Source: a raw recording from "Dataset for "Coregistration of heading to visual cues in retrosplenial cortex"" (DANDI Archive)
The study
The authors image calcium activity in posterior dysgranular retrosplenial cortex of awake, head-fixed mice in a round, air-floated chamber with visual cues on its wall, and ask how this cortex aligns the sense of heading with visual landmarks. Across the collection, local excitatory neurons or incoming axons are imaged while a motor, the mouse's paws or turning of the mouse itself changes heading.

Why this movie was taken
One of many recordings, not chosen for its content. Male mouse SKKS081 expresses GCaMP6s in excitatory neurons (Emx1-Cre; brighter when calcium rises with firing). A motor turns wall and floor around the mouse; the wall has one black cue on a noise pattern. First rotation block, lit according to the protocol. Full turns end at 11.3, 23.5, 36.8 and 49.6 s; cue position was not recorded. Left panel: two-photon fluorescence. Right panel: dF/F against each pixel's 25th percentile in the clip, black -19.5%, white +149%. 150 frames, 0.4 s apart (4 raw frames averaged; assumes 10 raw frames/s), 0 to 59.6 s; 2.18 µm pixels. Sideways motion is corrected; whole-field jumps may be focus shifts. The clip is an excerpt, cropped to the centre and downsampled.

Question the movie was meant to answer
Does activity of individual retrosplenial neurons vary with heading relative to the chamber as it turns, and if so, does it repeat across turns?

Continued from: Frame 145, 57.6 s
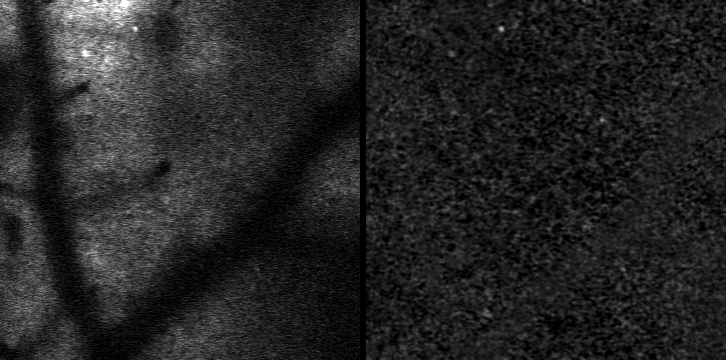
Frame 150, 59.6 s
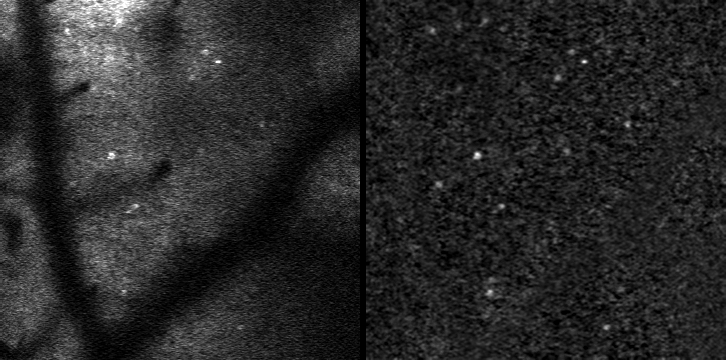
Firing restarts in small, separately timed groups as turn five passes from about 205° to 265°, so the lull was brief. A source just below the longer branch comes on by 58.0 s and persists, and one near the wedge tip peaks at 58.4 to 58.8 s, then fades gradually, as GCaMP6s does after a burst. In the upper tissue one source peaks at 58.8 s and its neighbour at 59.6 s. Above the longer branch a pair rises and fades together, but what is probably one member flares alone at 59.6 s. Such independence favours separate neurons over a shared focus shift.

The upper-tissue neighbour sits where a source peaked near 266° in turns one and three, and 59.6 s is again close to 267°. It also fired at many other headings in turn four, so this is weak evidence of tuning. The strong source beyond the wide vessel remains inactive.

The clip ends before another turn-end burst could be tested. Taken together, firing patterns are more alike at the same heading of different turns than at different headings, so activity does follow the chamber's rotation, but only loosely. Most single cells respond in some turns and not others, and the missing cue angle leaves the driver open.

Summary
Excitatory neurons in retrosplenial cortex combine visual landmarks with head-direction input, and GCaMP6s reports their firing as a slow, lagging signal. Because the chamber turned around a stationary head, visual motion, the cue and paw movement probably drove any heading-related activity, with little vestibular input. Firing stayed sparse and moved among small sets of soma-sized sources, most often in the wedge between the two large vessels. The lower wedge was active at 0.0 s and burst together at 10.0–10.4 s and 22.8 s, partly through the same sources, shortly before the first two turns ended, but not comparably at 36.8 s or around 48.8–50.0 s. Two sources toward the wide vessel fired near 140° from the starting heading: one at 4.4, 16.0 and 29.2 s and weakly at 55.2 s, the other at 16.4, 28.8 and 55.2 s. Neither fired clearly at 41.6–42.4 s. Activity was thinnest near 20.4, 31.2, 46–49.6 and 57.6 s. A strong source beyond the wide vessel fired almost continuously to about 15 s, then in ever rarer episodes, the last brief and weak at 45.2 s; a different source about 45 µm away fired at 30.8–34.0 s. Tissue fluorescence fell by roughly a fifth over the clip, so slow bleaching or drift may hide some later activity.

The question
Yes, but loosely. Across about 250 sources, firing patterns were more alike at matching headings of different turns than at mismatched headings, in all ten pairs of turns and beyond anything in 2,000 random shuffles of turn phase. The similarity was greatest for assumed periods of about 12.5–13 s, the length of a turn. Of 38 sources active around 16 s, 18 were active again around 29 s, where about six were expected by chance. Two further recordings from this protocol, one from the same mouse, show the same effect. Individual cells are unreliable: the turn-end burst (10.4, 22.8 s) then failed (36.8 s), and the two sources near 140° skipped turn four. The resting tissue texture stayed steady, so sudden focus jumps are an unlikely cause of these repeats. Five turns, an unknown cue angle and constant rotation mean that visual motion, or behaviour timed to the turns, could produce the same repeat.

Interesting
1. Repetition was strongest at about 120–150° from the starting heading, where activity peaked in turns two, three and five, while the lulls fell near 205° in turns three and five and near 280° in turns two and four. The cue may come into view, or prompt paw movement, near the shared phase. Confidence in the shared phase is moderate, in its cause low. Recording cue angle, pupil and paws, with reversed or dark turns, would separate these.

2. Close neighbours often had opposite time courses, as below the short branch at 34.0–34.8 s. The sources are roughly 9–16 µm across and a few carry streaks or tails (15.2, 16.4 s), so most are probably cell bodies with a piece of neurite in view, and preferences appear locally mixed. I am fairly confident of the separate timing. Tuning curves for segmented cells over many turns would test the mixing.

3. The strong source beyond the wide vessel was progressively lost, and remained inactive at 59.6 s. It covered nearly every heading of turn one, so it was probably not heading-tuned; its loss could reflect adaptation, changing arousal, or slow focal drift. Confidence in a biological cause is low. Imaging several planes with a static red marker, across later blocks, would distinguish these.

